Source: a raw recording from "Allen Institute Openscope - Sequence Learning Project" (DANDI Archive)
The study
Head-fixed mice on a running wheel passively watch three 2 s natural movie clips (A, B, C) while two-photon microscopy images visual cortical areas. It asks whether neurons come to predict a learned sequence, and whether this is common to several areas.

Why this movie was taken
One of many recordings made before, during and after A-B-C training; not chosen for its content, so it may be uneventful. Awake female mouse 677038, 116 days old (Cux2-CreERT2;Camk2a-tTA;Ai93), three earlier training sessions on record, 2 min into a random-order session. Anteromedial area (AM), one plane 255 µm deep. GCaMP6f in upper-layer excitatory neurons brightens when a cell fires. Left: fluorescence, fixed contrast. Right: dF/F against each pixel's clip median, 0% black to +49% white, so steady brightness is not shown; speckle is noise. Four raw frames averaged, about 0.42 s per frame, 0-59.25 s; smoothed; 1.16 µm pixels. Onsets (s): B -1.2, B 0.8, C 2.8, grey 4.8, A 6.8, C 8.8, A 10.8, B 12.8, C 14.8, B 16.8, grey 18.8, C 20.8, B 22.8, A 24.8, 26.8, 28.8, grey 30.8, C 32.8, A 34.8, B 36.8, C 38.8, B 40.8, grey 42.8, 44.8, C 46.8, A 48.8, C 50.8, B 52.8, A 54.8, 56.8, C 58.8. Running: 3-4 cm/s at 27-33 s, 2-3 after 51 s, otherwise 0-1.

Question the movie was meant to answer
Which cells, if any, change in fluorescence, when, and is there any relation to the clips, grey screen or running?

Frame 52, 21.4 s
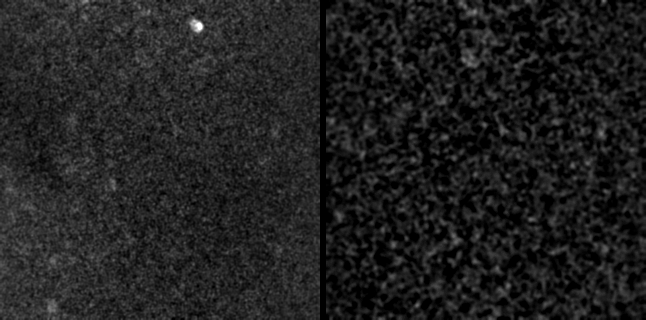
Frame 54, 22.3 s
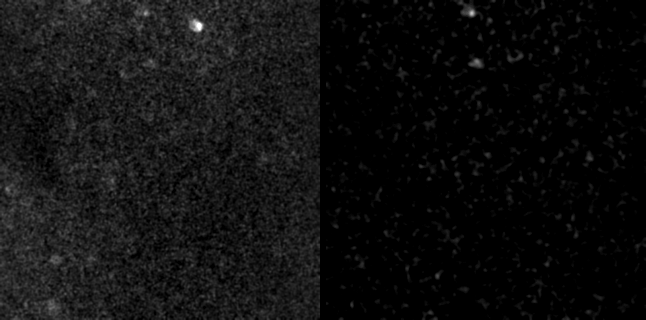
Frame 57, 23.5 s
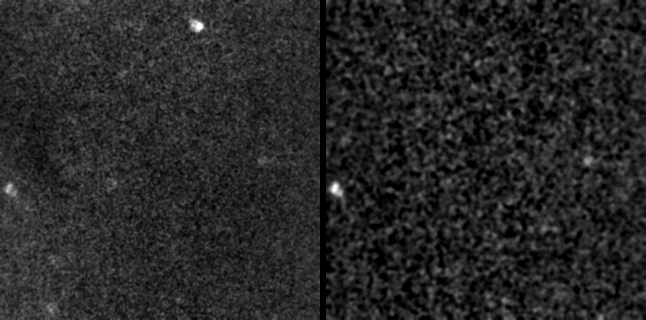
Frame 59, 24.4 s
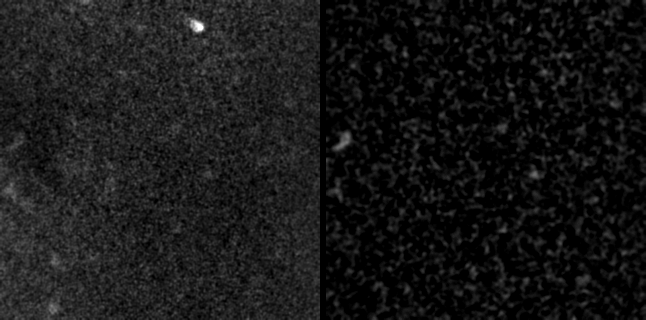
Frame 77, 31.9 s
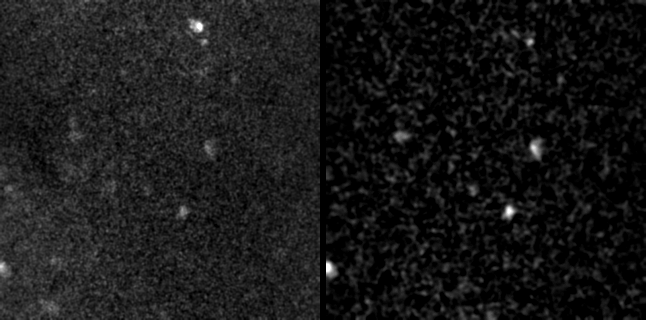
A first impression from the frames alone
One AM neuron bursts at a near-fixed phase of the 2 s stimulus rhythm, whatever the clip. Seen: its burst peaks at 19.3, 23.1, 25.2, 31.1, 43.3, 53.4 and 58.8-59.2 s fall about 0-0.6 s after a scheduled switch. Intervals between bursts are therefore near multiples of 2 s, although many switches draw no burst. A weak rise at 13.0-13.4 s has the same phase. The bursts precede or follow different clips and grey, and occur at rest and during running. Inference: that window is about 30% of each cycle, so seven of seven would be unlikely by chance for a cell and window chosen in advance, but both were chosen after the fact. The signal seems to start before some switches (already bright at 22.7 s, moderate at 58.4 s). Since the rhythm is regular even when clip order is random, anticipation of timing is possible as well as a response to change. Exception: it is bright in the first frame, 1.2 s into B.

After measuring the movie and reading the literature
One neuron fires at clip switches, not rhythm
In one minute of recording, a mouse visual-area neuron flashed mostly near 2-second stimulus switches, but at 9 of 10 changes to clip B or grey and only 2 of 15 changes to clips A or C, so it looks more like an ordinary visual response than a cell keeping the beat.

Not testable here: whole-session phase, unaveraged frames, jittered timing. And the strictest phase test I could run came out against significance. The claim is that one AM neuron bursts at a fixed phase of the 2 s beat whatever is shown, perhaps in anticipation.

Seen: the soma at (10,189) brightens by 33-68% in seven bursts, 7 of 7 peaking 0-0.6 s after a scheduled switch, with the first frame an exception. The field flickers with the screen, but the flicker is additive, uniform and too small to make these bursts. Averaging four raw frames blurs timing by 0.42 s, and the 59 s excerpt limits every count; neither creates the bursts, but both limit claims about phase. Clustering is p=0.0012 when rises are weighted (best of 20 cells), but p=0.019 and not significant after correction when distinct events, including small ones, are counted.

Content matters. Among 25 changes of stimulus, the cell responded above 10% at 9 of 10 changes to B or grey and 2 of 15 changes to A or C. That separates content from mere switching. The grouping was made after looking; corrected p is below 0.03 at thresholds of 10, 15 and 20%, but 0.20 and 0.08 at 25 and 30%. The exceptions, A at 24.8 s and C at 58.8 s, are large. The cell was silent at five repeats, but only two (B-B, grey-grey) are informative. 

Anticipation: at the best clock offset, a rise in the frame wholly before the switch occurred at 2 of 30 switches (46.8 and 58.8 s), and 3 of 30 at the early limit. The other early starts cannot be resolved at this frame rate.

Elsewhere, 13 phase-locked cells in three of five movies were mostly single-clip cells (11 of 13); two were mixed, one with only four events. So clustering on the 2 s grid is what clip-tuned cells usually produce. The same cell was not securely found a week earlier.

I favour an ordinary visual response to B onset and clip-to-grey change. Its cause is untested: response correlates with the step in screen light (rho 0.47), but this is confounded with clip identity. Chance and general change detection remain possible. This concerns one cell in one minute, not AM in general.

The dataset record does not mention it and no paper was found. The nearest opened paper, PMC10849505, already reports transition-locked, grey-onset and ramping activity in V1; only an AM example with natural clips is left.

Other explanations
1. General change detector (about 12%). For: 11/25 changes, 0/5 repeats. Against: 9/10 versus 2/15 within changes.
2. Chance alignment of spontaneous bursts, noticed afterwards (about 10%). For: strict phase test fails correction; content test fails at high thresholds. Against: the weighted phase test and the lower-threshold content tests agree.
3. Anticipation of switch times (about 6%). For: the frame wholly before the switch rose by more than 10% at 2 of 30 switches (46.8, 58.8 s) at the best time offset, 3 of 30 at the early limit (adds 30.8 s). Against: 27-29 of 30 switches show none. The grey-grey and B-B repeats drew no response, but those are the only 2 informative repeats; the 3 A-A repeats say little because A rarely drives the cell.
4. Stray light or processing (<1% for the large bursts): additive, uniform and too small.
5. Running (about 1%): large events at 0 cm/s (19.3, 43.3 s) and while running (31.1, 53.4, 59 s), from the supplied record; no statistical test was run.

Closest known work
PMC10849505 (opened) is nearest: layer 2/3 mouse V1, sequences of 250 ms gratings. Same: more cells active at onset or just before transitions after training, a group active about 300 ms after grey onset, and grey ramping present before training. Different: V1, fixed sequences, population averages over many trials.
PMC12094227 (opened): visual cortex clusters with onset, offset and off-step responses, and ramping that mimics anticipation. Different: spikes, task, omissions.
PMC8397750 (opened): V1 cells fire in brief, time-precise episodes of variable gain during a repeated movie. Different: one 30 s clip.
PMC11787536 (opening only): VIP and excitatory responses to omissions.
What is left as new: only an example in AM with random 2 s natural clips; no new kind of response.

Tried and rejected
Screen light as cause of the large bursts: rejected. Edge clipping: rejected. Frame timing: using stray light as a clock, the best offset here is -0.15 s, near-minimum -0.30 to -0.09. At the best value frame 22.69 s straddles its switch; at -0.30 it is almost wholly before it, so its early start is not settled. Clock fits in three other movies were poor (residual 0.37-0.59) and not used. Five repeats as a test of rhythm: too weak (Fisher p=0.13-0.55), and one A-A repeat reached 10% at the threshold. Re-identifying the cell at 109 days: predicted spot (about 20,198) holds a faint soma with one 20% event; the bright cell at (5,185) is about 15 px off; neither accepted. Event detection left only 5-22 testable cells per movie, so corrections are rough.

